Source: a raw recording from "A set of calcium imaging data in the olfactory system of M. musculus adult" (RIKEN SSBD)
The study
In vivo two-photon GCaMP imaging of the adult mouse olfactory system (sensory neuron cell bodies, their axon terminals in glomeruli, and mitral/tufted cells), comparing activity during nasal airflow and during odors at several dilutions.

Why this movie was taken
It is one trial (field anterior4, trial 1, rate 50, probably mL/min) of a series repeating airflow at rates including 50, 100, 200 and 300 over the same field. GCaMP (variant not recorded) reports calcium in mitral/tufted cell dendrites in olfactory bulb glomeruli. Both panels show the same 509 x 509 µm field. Left: fluorescence, gray, fixed contrast. Right: dF/F against the mean of 0-9 s; black no change, red +30%, yellow +80%, white +150% or more, blue -25%, cyan -50%. There are 104 frames, 0.429 s apart, 0.0-44.2 s of a 45 s recording, as a 3-frame running mean. Stimulus times are not recorded; onset near 13 s is only inferred from other sampled trials, and the offset is unknown. The detector offset is not subtracted; motion and bleaching are not corrected. Sniffs cannot be resolved; fast flicker or banding may be aliasing.

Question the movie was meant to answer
Does the calcium signal in mitral/tufted dendrites change during nasal airflow at this rate, and if so where, when and in which direction?

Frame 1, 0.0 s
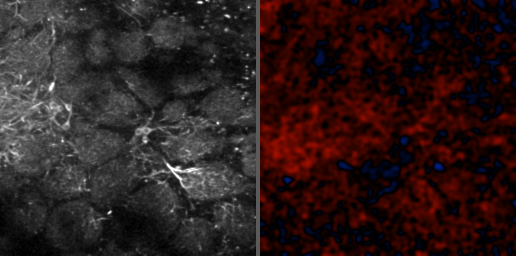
We are looking at the glomerular layer of the mouse olfactory bulb, where the apical dendrites of mitral and tufted cells branch into tufts and meet the axons of olfactory sensory neurons. Each rounded patch of textured neuropil is probably one glomerulus, and darker gaps separate it from its neighbours. In one, a thick dendritic trunk enters at the edge and splays into a tuft; beside another, a cluster of small, ring-like profiles may be external tufted cell bodies.

From other work, sensory neurons sharing one receptor converge on a glomerulus and release glutamate onto these tufts, while periglomerular and short-axon cells inhibit them. Many sensory neurons also respond to mechanical force, and airflow drives sensory axons in about half of all glomeruli (reviewed in PMC13116878), so airflow without odor could excite some glomeruli and, through inhibition, quiet others. This trial tests that with a low flow.

The dendrites now appear to be at rest. GCaMP sits slightly above its 0–9 s mean over most of the field, by about 4% overall and 8% in the fibre-rich neuropil, and slightly below it in scattered spots. No glomerulus stands out as a unit. Other trials of this field open with the same weak, field-wide excess, so it probably reflects the start of each scan, through early bleaching or settling, more than shared spontaneous activity.

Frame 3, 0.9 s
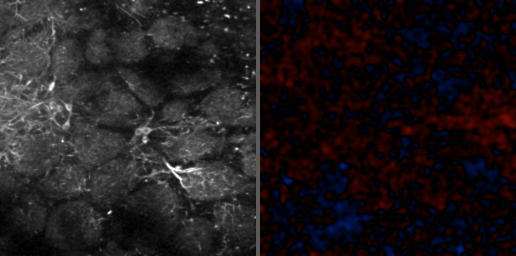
The dendrites lose most of their shared calcium-signal excess within about a second, well before the inferred airflow onset, so this is baseline behavior. GCaMP falls over most of the field, most clearly in the fibre-rich neuropil that began highest, and ends within about 1% of its 0–9 s mean.

The speed argues against slow, steady bleaching. Other trials of this field lose a similar opening excess in about the same time, which would be a strange coincidence for a spontaneous burst. Fast initial photobleaching or tissue settling as the scan begins is therefore more likely, although a breathing-linked burst at the start of every trial cannot be excluded.

A weak excess persists in a horizontal band at the field edge. One glomerulus within it stays near +4% while the rest of the field fades, so part of the band may be that glomerulus's own spontaneous activity. A patch around a large glomerulus on the opposite side dips slightly below the mean. It is too weak to call selective inhibition; movement or aliased sniffing could produce it.

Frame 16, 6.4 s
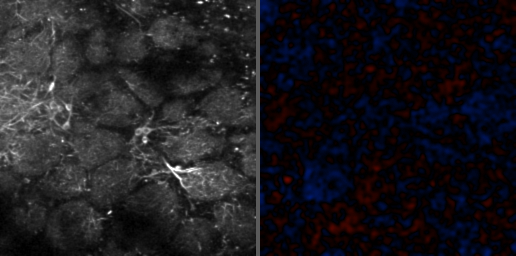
Individual glomeruli now fluctuate on their own, so the resting bulb is spontaneously active before the inferred airflow onset. A glomerulus near the field edge holds a weak GCaMP rise until about 2.6 s, then falls slightly below its mean. Across the field, another brightens as a unit at 3.4-4.7 s and dips by 6.4 s. A short process at its margin brightens slightly earlier, at 2.6-3.4 s, and may be a dendrite feeding that tuft. A compact, soma-sized spot beside this glomerulus peaks near 5.6 s and fades, perhaps a juxtaglomerular cell firing a burst.

Glomerulus-shaped, staggered changes fit shared input and electrical coupling among sister tufts better than bleaching or whole-field movement. External tufted cells burst spontaneously in other work and could drive this, though aliased sniffing could also produce it. The dips need not be inhibition, because the rises themselves lift the 0–9 s mean.

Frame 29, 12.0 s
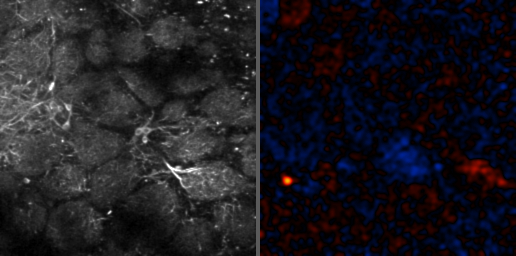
The glomeruli keep bursting and pausing independently, still before the inferred airflow onset. The glomerulus that burst at 3.4-4.7 s sinks further at 7.3-8.2 s, then returns near its mean by about 10.3 s. An inflated baseline alone would not explain that recovery, so a real pause is likely, perhaps feedback inhibition or recovery after bursting.

In the thick-trunk glomerulus, GCaMP rises by 7.3 s and stays high to 12.0 s, but mainly in the part of the tuft away from the trunk. A soma-sized spot at the trunk is raised at 7.3-10.3 s and quiet by 11.2 s, possibly a tufted cell driving the tuft. Several others brighten at 9.4-10.3 s and mostly fade, while neuropil beside the ring-like cells dips from 10.3 s onward.

The putative juxtaglomerular cell fires again, more strongly, by 12.0 s, which suggests intermittent intrinsic bursting. Any airflow response must stand out from this activity.

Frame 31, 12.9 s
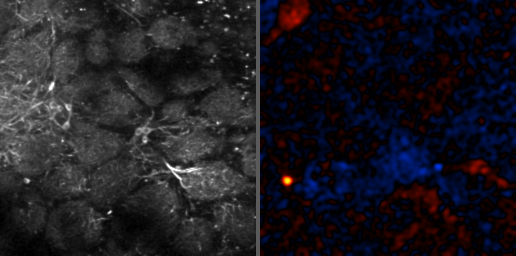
One glomerulus at the field's corner is now becoming active as a unit. Its tuft GCaMP was already slightly raised at 12.0 s and climbs through 12.4 s to roughly +10-20% at 12.9 s, filling its outline. Shared excitation of sister dendrites would explain this. It is more likely another spontaneous burst than the first airflow response: the rise starts before the inferred onset, the same glomerulus made smaller rises near 8.6 and 11.2 s, and it shows no such rise at 12.4-12.9 s in repeats of this trial.

The putative juxtaglomerular cell keeps climbing to about +80-90%, so calcium is still entering faster than it is cleared. The large glomerulus below the ring-like cells gains a weak rise, mainly along its upper margin.

Meanwhile the dip beside the ring-like cells persists and extends weakly toward the juxtaglomerular cell, and the thick-trunk tuft's active region shrinks. Lateral inhibition could link these opposite changes, but reduced spontaneous drive or slight movement could also explain the dips. The field has no common direction yet.

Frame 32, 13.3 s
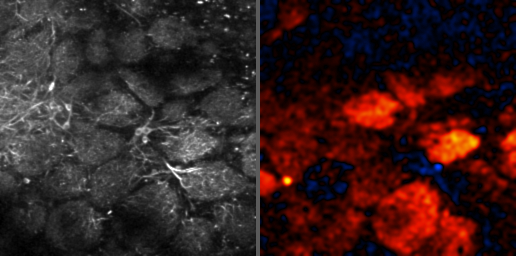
Several glomeruli now switch on almost together, the first clear candidate for an airflow response. Within one frame interval, the glomerulus between the ring-like cells and the thick-trunk one climbs to roughly +45-60%, while the large glomerulus below, a cluster above and others at the field edges reach about +25-40%. Repeats at this rate recruit the same glomeruli at the same moment, so this event is locked to the trial. GCaMP fills most of each outline, so sister dendrites are probably excited by shared sensory-neuron glutamate, amplified by external tufted cells. Mechanosensitive sensory neurons could start this, but a stimulus-locked sniff or trace odor in the air could too. Averaging blurs the onset.

Recruitment is selective: the thick-trunk tuft gains little, its trunk and soma-sized spot stay below baseline, and a lower-left glomerulus remains near or slightly below its mean. The dip beside the ring-like cells mostly reverses, so airflow is not deepening it there; out-of-focus fluorescence may contribute to the weak surrounding rise.

The corner glomerulus falls as the others rise, which makes its earlier activity more likely a spontaneous burst. The juxtaglomerular cell stays active.

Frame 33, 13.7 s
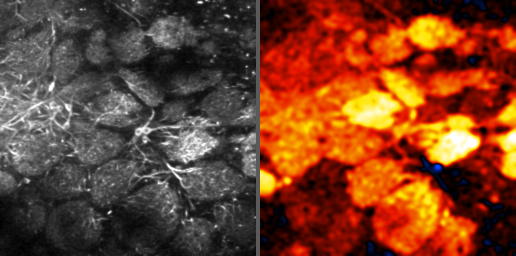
The bulb is now in a broad, excitatory response, and the near-synchronous recruitment across so many glomeruli makes a chance coincidence of spontaneous bursts unlikely. The glomerulus that led at 13.3 s climbs past +120%, with a core at the +150% limit, its neighbour above the ring-like cells passes +100%, and the fibre-rich neuropil reaches about +40-60%. The structures hold their positions, so tissue movement is a poor explanation.

Other glomeruli join: an upper one rises from near baseline to about +70-80%, and one beside the large lower glomerulus to about +50%. This later start need not be a real latency difference. In this trial and its repeats the first rise is weakest at the upper border of the field and strongest at the lower one, as expected if a line-by-line scan reaches the lower tissue later within the same frame. Delays shorter than a frame therefore cannot be assigned to input strength or circuit recruitment. The ring-like cells also brighten, consistent with tufted somata being driven, although overlying neuropil may contribute.

The response stays graded. The thick-trunk tuft rises little and its trunk and soma-sized spot remain below baseline, possibly through lateral inhibition or loss of their earlier spontaneous activity. The lower-left glomerulus loses its dip but barely rises. The juxtaglomerular cell does not climb with the field, supporting separate timing.

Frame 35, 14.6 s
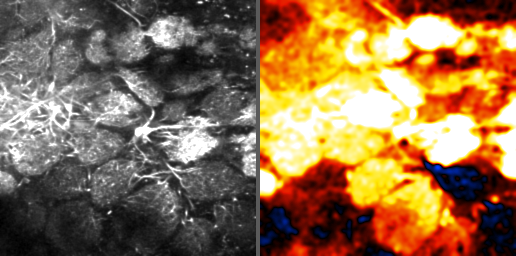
The bulb response now splits in two directions: most recruited tufts are still accumulating calcium, while the thick-trunk tuft and a few lower-left patches begin to drop below rest. The leading glomerulus and its neighbours pass +150%, the top of the scale, and much of the fibre-rich neuropil approaches or passes it, so true peaks are hidden. The ring-like cells and the dendrites running into the leading glomerulus brighten with it. This strengthens their identification as external tufted cells, although one dark spot beside them stays near baseline.

The thick-trunk glomerulus does the opposite. Its dip was still confined mostly to the trunk at 14.2 s. By 14.6 s the tuft has lost its small rise, and patches of it are 5-10% below the mean. Patches in the lower-left glomeruli also sink. Stray light from active neighbours would mask such losses, so inhibition through short-axon and periglomerular cells is plausible. Withdrawn spontaneous drive could also contribute.

The large lower glomerulus already weakens in its lower part, so the excitation no longer rises everywhere.

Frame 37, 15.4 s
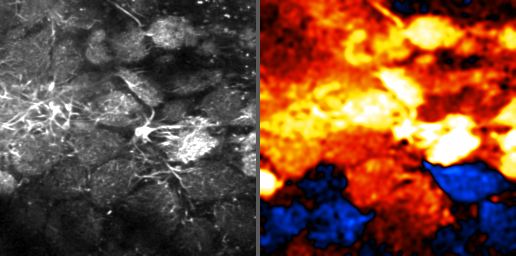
The excitatory response has passed its peak in most glomeruli, while suppression deepens and spreads. The large lower glomerulus falls from about +70-80% to roughly +25%, and much of the fibre-rich neuropil also loses GCaMP signal, slightly by 15.0 s and faster by 15.4 s. This speed fits calcium clearance after drive weakens, through adaptation, feedback inhibition or the end of a sniff or stimulus. The leading glomerulus, its nearby cell cluster and a small glomerulus at the opposite edge remain near or above +150%. They may have stronger, longer input, or simply higher hidden peaks.

Suppression now fills whole glomeruli: the thick-trunk tuft averages -10% at 15.0 s and about -17% by 15.4 s, its lower neighbour reaches about -10%, and at least two lower-left glomeruli join at a similar depth. These sharp glomerular outlines, with structures in place, weaken the axial-shift explanation. The lower-left and lower-neighbour dips also follow the excitation in repeats at this rate, so they are part of the response. Lateral inhibition outlasting excitation would fit, as would lost tonic drive. Fading stray light from active neighbours could also unmask dips that began earlier, so inhibition itself need not be strengthening.

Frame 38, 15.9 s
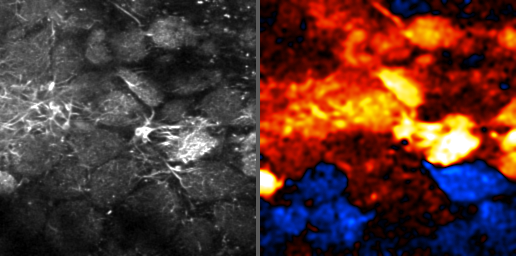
The excitatory response is now collapsing across most of the field, but at different rates. The large lower glomerulus falls from about +25% to near rest, the upper-edge glomerulus roughly halves, and the glomerulus above the ring-like cells drops below the top of the scale to about +90%. A loss this fast fits calcium clearance after most of the synaptic drive has stopped. The core of the leading glomerulus and the small opposite-edge glomerulus still reach about +150%, so sustained input or a higher hidden peak remains possible.

In the fibre-rich neuropil, individual dendrites now stand out from a fading diffuse signal, probably because they hold calcium longer or because out-of-focus haze is clearing. The putative juxtaglomerular cell, near +60% at 14.2 s, is back at rest, so its burst ends with the field-wide response.

Suppression fills another lower-left glomerulus to its border at about -10 to -15%, while the thick-trunk tuft deepens only to about -20%. Part of the new dip may be unmasked by dimming neighbours, but suppression clearly persists as excitation fades, consistent with lasting inhibition or lost tonic drive.

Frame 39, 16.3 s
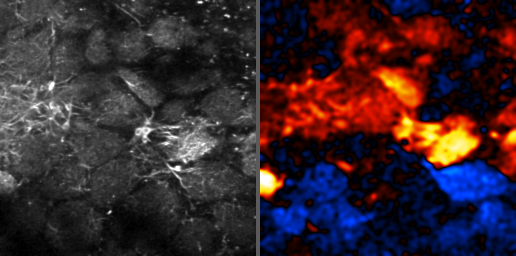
Synaptic drive to most tufts has probably stopped, and the dendrites are clearing their calcium. The fibre-rich neuropil falls by more than half in one frame interval, to roughly +20%, with a few dendrites still standing out at about +40%. The leading glomerulus now drops below the top of the scale to about +90%, so its earlier persistence was probably a higher hidden peak decaying later, with less need for sustained input. The ring-like cells fall with it. Only the small opposite-edge glomerulus keeps a core near +150%.

The large lower glomerulus is back near rest, while tissue around it and an upper-left area dip slightly and patchily below the mean. That may be mild undershoot or an inflated baseline.

The thick-trunk tuft deepens only slightly, to about -21%, although its bright neighbour has dimmed sharply. Fading stray light should have deepened that dip more, so unmasking explains little here unless recovery is offsetting it. Persistent inhibition or lost tonic drive remains more likely.

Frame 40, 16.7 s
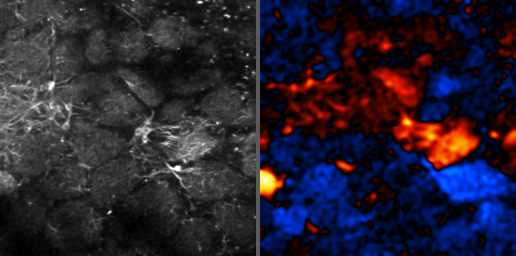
Calcium clearance continues throughout the excited network, and the slower structures now stand apart. The glomerulus above the ring-like cells drops by more than half, to about +20%, the leading tuft halves to about +45%, and the fibre-rich neuropil's diffuse signal nears rest. The small opposite-edge glomerulus finally leaves the top of the scale, at about +100%, so it too is decaying.

One spot among the ring-like cells stays near +85% while the tuft beside it fades. If it is a tufted cell body, its smaller surface-to-volume ratio could slow calcium removal, though continued firing is possible. Some dendrites in the fibre-rich neuropil likewise outlast their surroundings.

A very shallow dip of about 3-4% now joins up across the large lower glomerulus and the upper-left area, and glomeruli beyond the ring-like cells fall further, to about -10 to -15%. Bleaching is too slow to spread it this quickly. Post-excitatory inhibition, lost spontaneous drive or fading stray light fit better. The thick-trunk tuft holds near -22%, so its stronger suppression remains distinct.

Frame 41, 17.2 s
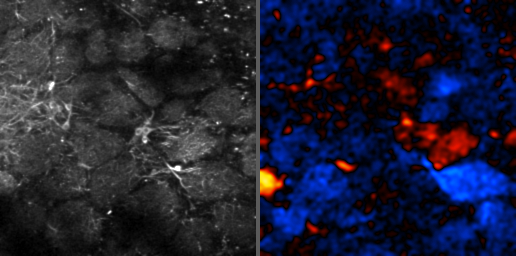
The excited dendrites continue to clear calcium, and GCaMP in the leading tuft falls from about +45% to about +17%. It has lost half or more of its excess in each of the last two frame intervals, as expected for passive decay after synaptic drive has ended. The bright spot among the ring-like cells falls less steeply, from about +85% to +55%, so slower removal from a soma or thick dendrite, or a little continued firing, remains plausible there. The fibre-rich neuropil is near or slightly below rest, except for a few dendrites.

The small opposite-edge glomerulus declines less, to about +70%, so it may still receive some input. The short process at the margin of a lower-left glomerulus, which had dipped to about +20% at 15.4 s, has brightened again to nearly +40% while its tuft sinks to about -15%. That process must have its own drive or belong to a different cell.

Beyond the ring-like cells, one glomerulus deepens to about -20%, while the thick-trunk tuft stays near -23%. Suppression therefore outlasts most of the excitation. Slow inhibition or lost tonic drive fits, although fading haze may help reveal the newer dip.

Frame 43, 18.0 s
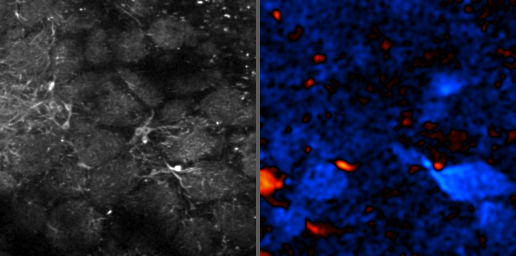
The excitatory response is almost over, leaving a bulb with mostly quiet tufts and a few firmly suppressed ones. GCaMP in the leading tuft falls from about +17% to its 0-9 s level. Its decay since 16.3 s corresponds to a time constant near 0.5 s, as expected for clearance and indicator decay without renewed input. The bright spot among the ring-like cells drops to about +15%, and the fibre-rich neuropil now sits mostly just below rest. The small opposite-edge glomerulus declines to about +40%, still lagging.

The thick-trunk tuft stays near -24%, almost 3 s after its dip filled the glomerulus, and the glomerulus beyond the ring-like cells also holds. With little neighbouring haze left to fade, this persistence favours ongoing inhibition or lost tonic drive. The soma at the trunk, about 14% below its mean at 13 s, has climbed to about +20% since 16 s while the tuft beside it stays low. The same soma brightens after the excitation in repeats at this rate, so it is probably a separate cell with delayed activity and not an edge moving. The process at the margin of a lower-left glomerulus also persists near +40%, while the juxtaglomerular cell is silent.

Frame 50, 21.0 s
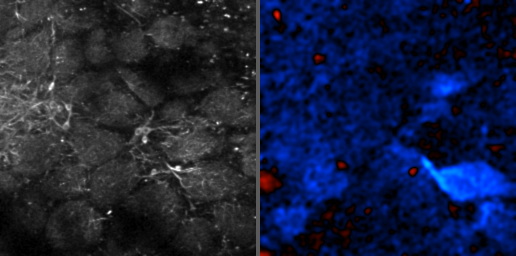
Most excitation has ended, and the bulb's last active elements are now running down while suppression persists selectively. The small opposite-edge glomerulus falls from about +40% to +12%, and the short process at the margin of a lower-left glomerulus holds near +40% until 19.3 s, then loses most of its signal by 21.0 s. Both outlast the leading tuft by seconds, so gradually waning firing or input is more likely than clearance alone. A second short process, at the border of a larger lower-left glomerulus, returns near rest by about 19.7 s. The juxtaglomerular cell stays silent.

The soma beside the thick trunk also dims and loses its excess after about 20 s, which fits a cell falling quiet.

The thick-trunk tuft sinks slowly to about -27% and its trunk to about -31%, some six seconds after the dip filled the glomerulus, and the glomerulus beyond the ring-like cells holds near -20%. The larger lower-left glomerulus is already close to rest, while its two neighbours and the glomerulus below the thick-trunk one stay near -15%. Such unequal recovery argues against uniform bleaching and favours glomerulus-specific inhibition or lost tonic drive. The rest of the field lies a shallow 5-9% below its mean, as it also does after the excitation in repeats. Airflow may still be on, so this need not be an aftereffect.

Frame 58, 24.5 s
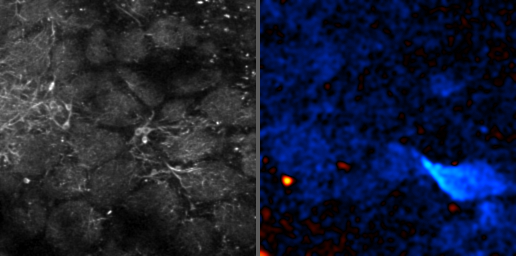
The bulb is settling back toward scattered spontaneous activity, while the suppressed glomeruli recover at different rates. The lower-left edge glomerulus climbs from about -16% to near rest by 24.5 s, its neighbour only from -14% to about -8%, and the one beyond the ring-like cells moves from about -20% to roughly -12%. The glomerulus below the thick-trunk one still holds near -15%. The thick-trunk tuft stays near -30%, and its trunk sinks to almost -40%, now some nine seconds after the dip filled the glomerulus. Such a long hold is harder to explain by brief synaptic inhibition alone; lost tonic drive or maintained inhibition fits better. Its structures stay in register, so a change of focus is a poor explanation.

As the small edge glomerulus loses its last excess, the soma-sized juxtaglomerular cell beside it, silent since about 16 s, fires again: its GCaMP rises abruptly to about +60% by 22.3 s and holds near +80-90%. It is the same cell that burst at 12-14.6 s, now with no field-wide response, so it can clearly fire on its own timing. The lowest cell among the ring-like ones rises more modestly at 22.3-23.6 s and falls back, which fits a brief spontaneous burst.

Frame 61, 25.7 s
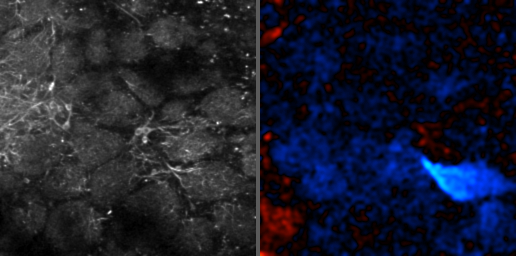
The bulb is back to independent, glomerulus-by-glomerulus activity. A lower-left glomerulus at the field edge switches on as a unit: its tuft GCaMP leaves rest by 24.9 s, reaches about +10% by 25.3 s and holds there. Shared spontaneous drive, perhaps external tufted cell bursting, fits this, as would a change in airflow or sniffing. The rise is weak and local, unlike the near-synchronous recruitment at 13.3 s, so it does not look like a second field-wide response.

The juxtaglomerular cell that held near +80-90% falls smoothly to about +20% in 1.2 s, with its soma dimming. The cell has probably stopped firing and is clearing calcium somewhat more slowly than the leading tuft did.

A weak rise also appears along the leading glomerulus, next to the ring-like cells, and in an upper-left edge process. The thick-trunk tuft still sits near -30% and its trunk near -38%, unaffected by this returning activity.

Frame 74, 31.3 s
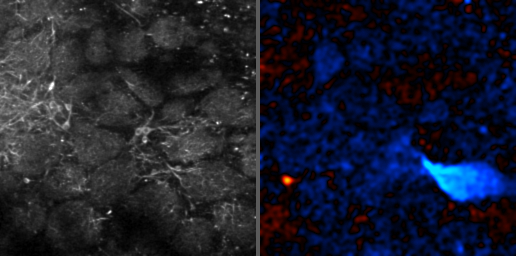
The thick-trunk glomerulus is sinking further while spontaneous bursts come and go around it. GCaMP in its tuft drops gradually from about -30% to roughly -37%, deepest toward the trunk at about -41% and sharply confined to the glomerulus. A slow, continuing loss some 16 s after the dip filled the glomerulus fits residual calcium running down after lost tonic drive, or maintained inhibition, better than one brief inhibitory event. Neighbouring glomeruli do not sink alike and the fine dendrites stay in register, so drift is unlikely to explain it.

Elsewhere, a glomerulus above the leading one brightens as a unit to about +10% at 27.5-28.3 s and is back near rest by 29.6 s, a short burst. The lower-left edge glomerulus holds near +10% until 28.3 s and then wanes. The glomerulus below the thick-trunk one finally returns to rest at about 28 s. A small upper-left glomerulus dips to about -10% from 29.6 s.

The juxtaglomerular cell that had just fallen quiet starts again at 30.5 s and exceeds +60% by 31.3 s, which suggests intermittent bursting.

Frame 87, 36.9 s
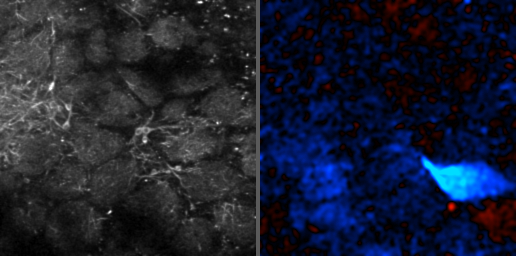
Two neighbouring lower-left glomeruli, the upper of which had come close to rest only at about 28-29 s, are falling quiet again with no field-wide excitation in view. Tuft GCaMP begins to sink at about 33.0 s and by 34.3 s reaches roughly -15% in the upper glomerulus and -10% in the one below, holding there to 36.9 s. A pause in spontaneous drive would explain this, as would inhibition from sources outside this plane. Dips like these can therefore arise without a visible burst in neighbouring tufts, so not every earlier dip need be airflow-driven.

The soma-sized cell beside them stays strongly active until about 35.2 s, then falls to rest by 36.9 s, completing another burst. If it were an inhibitory periglomerular cell it could have helped start the dip, but the dip outlasts it.

The thick-trunk tuft remains near -40%, so its decline is levelling off. The small upper-left glomerulus recovers, and a soma-sized spot below the thick-trunk glomerulus brightens to about +30% by 36.9 s, perhaps another cell starting to fire.

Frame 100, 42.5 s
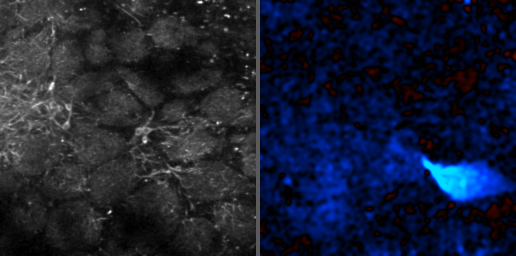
The bulb nears the end of the trial in weak, local spontaneous activity, with one glomerulus still strongly suppressed. The paired lower-left dips ease slightly at different times: the upper glomerulus lifts from about -16% to -10% between 38.6 and 39.5 s, the lower from -12% to about -9% by 41.2 s, and the upper is sinking again by 42.1 s. Staggered changes fit separate changes in local drive or inhibition.

The cell below the thick-trunk glomerulus, raised by about 20-30%, and the nearby edge glomerulus, raised by under 10%, wane after 39.5 s. Beside the ring-like cells, the shallow dip of about -10 to -15% that has been present since the end of the excitation persists almost unchanged. The faint deficit of about 5% across the field could be slow bleaching or reduced shared activity.

The thick-trunk tuft and trunk hold near -40%, some 27 s after the dip filled the glomerulus. Bleaching alone cannot explain so selective a loss; withdrawn tonic drive or maintained inhibition remains likelier. Its onset near the common excitation suggests a link with airflow, but this single trial cannot establish one.

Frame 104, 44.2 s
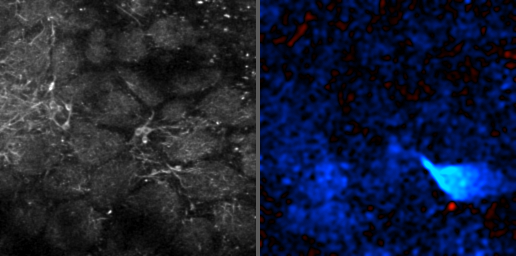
The bulb ends the trial in weak, local activity, with no new field-wide response. The cell below the thick-trunk glomerulus starts another burst: its GCaMP leaves rest around 42.9 s, reaches about +30% and holds there. The tuft beside it does not follow, so the cell is active independently of that tuft. The upper of the paired lower-left glomeruli sinks gradually back to about -15%, which fits a fluctuating local drive better than steady bleaching. A short upper-left process rises weakly, though slight movement could explain that.

The thick-trunk tuft and trunk stay near -40%. A faint dip still runs from the trunk toward the persistent patch beside the ring-like cells, perhaps because they share a dendrite.

Overall, this trial shows a rapid, graded excitation starting at the inferred airflow onset and fading within about five seconds, plus selective suppression that outlasts it. Repeats of the trial reproduce the excitation and the shorter lower-left dips. They do not reproduce the lasting thick-trunk loss: that tuft starts dimmer, and in one repeat falls before onset, as if leaving a spontaneously active state. Trials without airflow are still needed to attribute any of this to the flow itself.

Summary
Mitral and tufted dendrites in each glomerulus receive sensory-neuron glutamate, while periglomerular and short-axon cells inhibit them. Before 13 s, individual glomeruli and juxtaglomerular cells rose and paused independently. At 13.3 s several tufts switched on almost together. By 14.6 s the leading glomerulus and its neighbours exceeded +150%, although the large lower glomerulus was already weakening. GCaMP then fell with a time constant near 0.5 s in the leading tuft, consistent with calcium clearance after drive ended. Most excitation was gone by 18 s, leaving most of the field 5-9% below its mean until about 24 s. A soma at the thick trunk and a short process beside a lower-left glomerulus stayed active for seconds longer. The neighbouring thick-trunk tuft began to dip at 14.6 s, averaged about -17% at 15.4 s, -24% at 18 s and nearly -40% after 31 s, and had not recovered at 44.2 s. Lower-left glomeruli dipped by 10-17% and recovered at different times, and scattered spontaneous activity returned.

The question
Largely answered: dendritic calcium changes selectively and in both directions at the inferred airflow onset. Excitation begins at 13.3 s in the glomerulus between the ring-like cells and the thick-trunk glomerulus, in the large lower glomerulus and in others, and spreads through the fibre-rich neuropil by 13.7-14.6 s. Suppression fills the thick-trunk and some lower-left glomeruli at 15.0-16.3 s. Three repeats at this rate, and one trial each at 100 and 200, switch on the same glomeruli at the same moment, so the excitation is locked to the trial; the lower-left dips recur clearly in the repeats. The order of onset among glomeruli follows the scan lines and cannot be read as latency. In the single trial at 200 the leading tuft was still near +70% at 19-21 s, which hints that stronger flow prolongs the response. Airflow itself is not proven as the cause: stimulus times are unrecorded, sniffs are unresolved, and there is no trial without flow. Airflow-driven sensory input to about half of glomeruli is known from other work (reviewed in PMC13116878).

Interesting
1. The most strongly excited glomerulus borders the most lastingly suppressed one, but the lasting part is probably a change of state. The thick-trunk tuft began this trial about twice as bright as in one repeat, where it barely changed. In a repeat and at 100 and 200, where it began at intermediate brightness, it fell at onset toward a similar low level and then recovered to differing degrees; in another repeat it fell before onset. Airflow may therefore end a tonic activity that comes and goes by itself, through lateral inhibition or lost drive. I am fairly confident about the varying state, not about the mechanism. Test with longer baselines, trials without flow, local GABA-receptor block and sensory-terminal imaging.

2. Excitation ended at different times: the large lower glomerulus was near rest by 15.9 s, while the small opposite-edge glomerulus was still at about +40% at 18.0 s. Repeats at this rate show the same contrast. Input duration may differ between glomeruli. I am fairly confident, although saturated peaks and overlapping neuropil complicate timing. Test with faster imaging, unsaturated traces and a sniff record, alongside sensory-terminal imaging.

3. One juxtaglomerular cell beside the small edge glomerulus bursts repeatedly, near 5.6, 12-14.6, 22-25 and 30.5-36 s. Three of these bursts occur without any field-wide response, perhaps through intrinsic bursting, and the second starts before it. In most repeats the cell also rises weakly with the excitation, so it may be driven by airflow too, unless that rise is stray light from its neighbour. Its identity is unknown. Test with cell-type labels, targeted recording and synaptic blockers.

